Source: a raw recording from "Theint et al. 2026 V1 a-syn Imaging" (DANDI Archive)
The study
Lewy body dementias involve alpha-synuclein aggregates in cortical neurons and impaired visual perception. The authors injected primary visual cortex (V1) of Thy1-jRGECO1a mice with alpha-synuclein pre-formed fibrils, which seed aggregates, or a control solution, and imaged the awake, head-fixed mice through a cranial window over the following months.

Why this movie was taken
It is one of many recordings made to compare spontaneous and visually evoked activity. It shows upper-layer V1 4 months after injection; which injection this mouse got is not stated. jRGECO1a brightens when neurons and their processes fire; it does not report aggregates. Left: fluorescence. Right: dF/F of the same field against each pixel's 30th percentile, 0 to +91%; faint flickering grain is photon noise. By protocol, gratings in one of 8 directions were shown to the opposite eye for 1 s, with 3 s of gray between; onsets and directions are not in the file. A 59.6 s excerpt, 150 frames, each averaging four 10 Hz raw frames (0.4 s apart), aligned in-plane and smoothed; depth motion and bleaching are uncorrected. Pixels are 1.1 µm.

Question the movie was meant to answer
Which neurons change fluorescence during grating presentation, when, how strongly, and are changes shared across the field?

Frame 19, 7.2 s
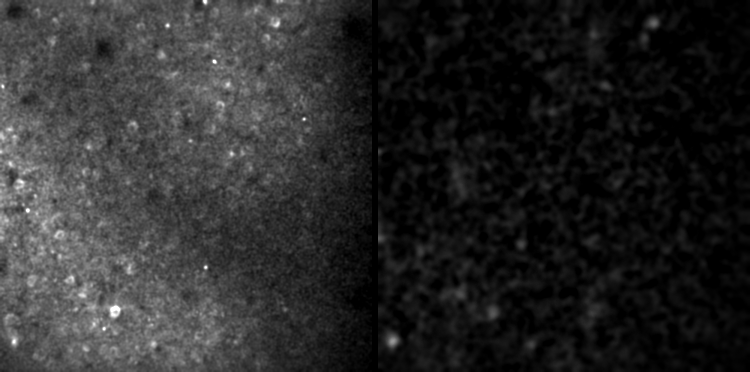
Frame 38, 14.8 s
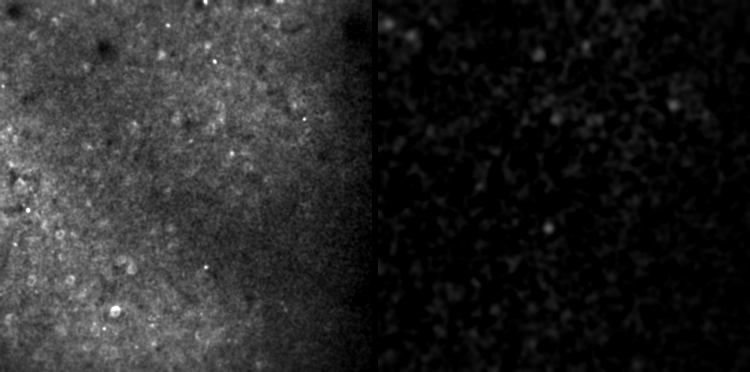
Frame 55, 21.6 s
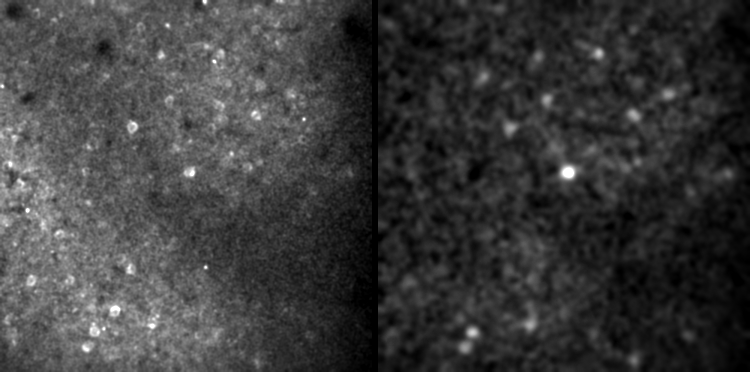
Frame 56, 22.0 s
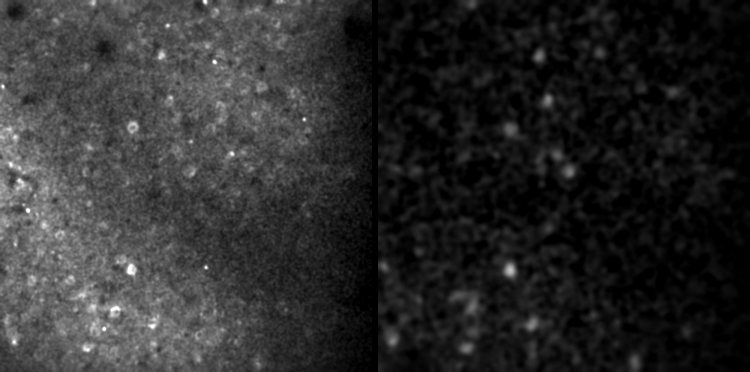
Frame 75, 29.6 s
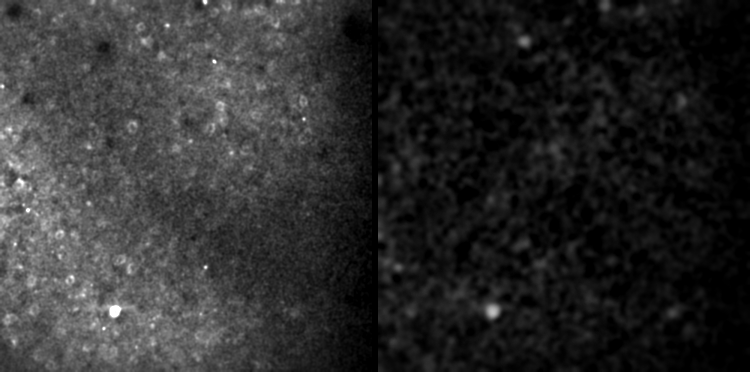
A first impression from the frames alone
The beat-linked group is already active at 7.2 s, when the shared neuropil beat is nearly absent, and is not exclusive to the beat. At 7.2 s the upper-right neuron and the lower-left corner soma, the same sites that recur at 43.6, 47.6 and 59.6 s, are raised together while neuropil is falling. The beat due at 7.6 s was barely visible in neuropil. The somata may therefore follow the stimulus even when the shared signal fails. The corner soma and lower-field source are also raised at 11.6 s. However, these two are also active mid-cycle (40.8, 52.4 s), so the summary's 'always at the same point' holds for co-activation of the full group, not for each member. Inference: a stimulus-related subnetwork with partly independent members, separable from the field-wide signal.

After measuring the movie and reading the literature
Some visual neurons respond when field-wide glow is weak
In one mouse's visual cortex, three of four chosen cells still tended to brighten on the 4-second grating rhythm when the surrounding tissue barely brightened, though they did so only about half as often as when it brightened strongly, which is how ordinary, variable visual neurons behave.

Untested first: stimulus onsets and directions are not in the file, so no response can be tied to a grating, and the source paper could not be opened.

The first reader saw an upper-right neuron (A) and a lower-left corner neuron (C) light up at 7.2 s while neuropil dimmed, and proposed a group separable from the field-wide beat. The pair is real: 5.1 and 4.3 noise SD after neuropil subtraction, above the 99th percentile of random sites. The 7.6 s beat is weakest or second weakest of 15 by four measures. But that is two sites of four. The second upper-right soma (B) follows at 7.6-8.0 s and the lower-field source (D) does not respond. At 11.6 s D is raised, the corner cell is not. Mid-cycle activity of C and D is confirmed.

Do cells respond when the shared signal is weak? Three of four do. On the five weakest beats B, C and D rise above gray windows (p=0.013 or less, also without the 7.6 s trial). A does not (p=0.10). Cell-trials above 4 SD number 6 of 20, against 12 of 20 on the strongest beats, so separation from the shared signal is partial. Of 18 other locked sites, 17 show the same persistence, but they were selected for locking.

All four sites lock to 4 s. Locked sites occur in 4 of 4 grating and 0 of 2 spontaneous movies, but 12 of 120 random sites here lock too, so some residual neuropil survives subtraction.

Joint events exceed phase-locked chance (8 frames against 3.4, p=0.011; 3 SD, p=0.035), yet A with C alone does not (p=0.06), the cells were picked for co-activity, and all four respond in only 2 of 15 trials at 4 SD. An eight-trial repeat (p=0.02) hints at direction tuning; population tests are mixed and one gray control also passes, so it is a lead only.

Could processing have made this? Averaging to 0.4 s blurs order: A and C leading B is one frame. A 60 s excerpt gives 15 trials. The percentile baseline and display scale do not create it, since I used the fluorescence panel. Single-plane imaging leaves depth motion, which could alter the field-wide beat; 0 of 6 inert puncta jump at 7.2 s, though one locks weakly.

The ordinary account is likeliest: variable visual neurons beside a coherent neuropil response, as in PMC5519560, where neuropil is the more reliable signal. Little is left as new.

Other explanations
1. The 7.2 s event is a spontaneous coincidence (about 30%): A and C lead B by one frame or more, C is active mid-cycle, A-C excess is only p=0.06, and A is not reliable on weak beats.
2. Fixed stimulus-related subnetwork beyond shared drive (about 10%): joint excess p=0.011 to 0.035, but sites were chosen for co-activity, and shared tuning or arousal would give the same; all four respond in only 2 of 15 trials at 4 SD.
3. Neuropil leakage (<10%): the 7.2 s signals stand while neuropil falls and at 0.7x or 1.0x subtraction; but 12 of 120 random sites lock after subtraction, so a residue of local neuropil or out-of-focus cells exists.
4. Motion or focus (<10% for the soma events): 0 of 6 puncta follow. Uncorrected depth motion could still shrink or enlarge a field-wide beat, so 'the shared signal fails' may partly be optical; not excluded.

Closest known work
Nearest: PMC5519560 (passages read): two-photon, mouse V1, drifting gratings. Same: coherent neuropil response beside much more variable somata; neuropil not a simple sum of nearby cells. Differs: OGB/GCaMP6s, no fibrils; neuropil is the more reliable there (Fano factors 5-20 times smaller). Left as new: only single-trial examples of somata responding at a small neuropil beat, which cell variability already allows. 
PMC8376248 (passages read): V1 ensembles, stable and transient membership over weeks, one direction per mouse. 
PMC8643497 (passages read): fibril-seeded mice, S1 and whisking, no gratings. 
PMC13171287 (abstract in search only): strongly and weakly population-coupled neurons in macaque V1/V4.

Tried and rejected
Every-fourth-trial (same orientation) grouping: not significant here (p=0.62 all, 0.50 locked), although it passed in 627 (p=0.015, 0.044). First centre for A missed the soma (2.6 SD at 7.2 s, locking p=0.07); recentred in checks. Lag-8 with common gain removed: no support at response phases. Spontaneous movie of the same mouse: no registration, read-out discarded. Puncta as motion source: 0 of 6 jump at 7.2 s. 'Weak beat' depending on its definition: four tried, same direction in all.

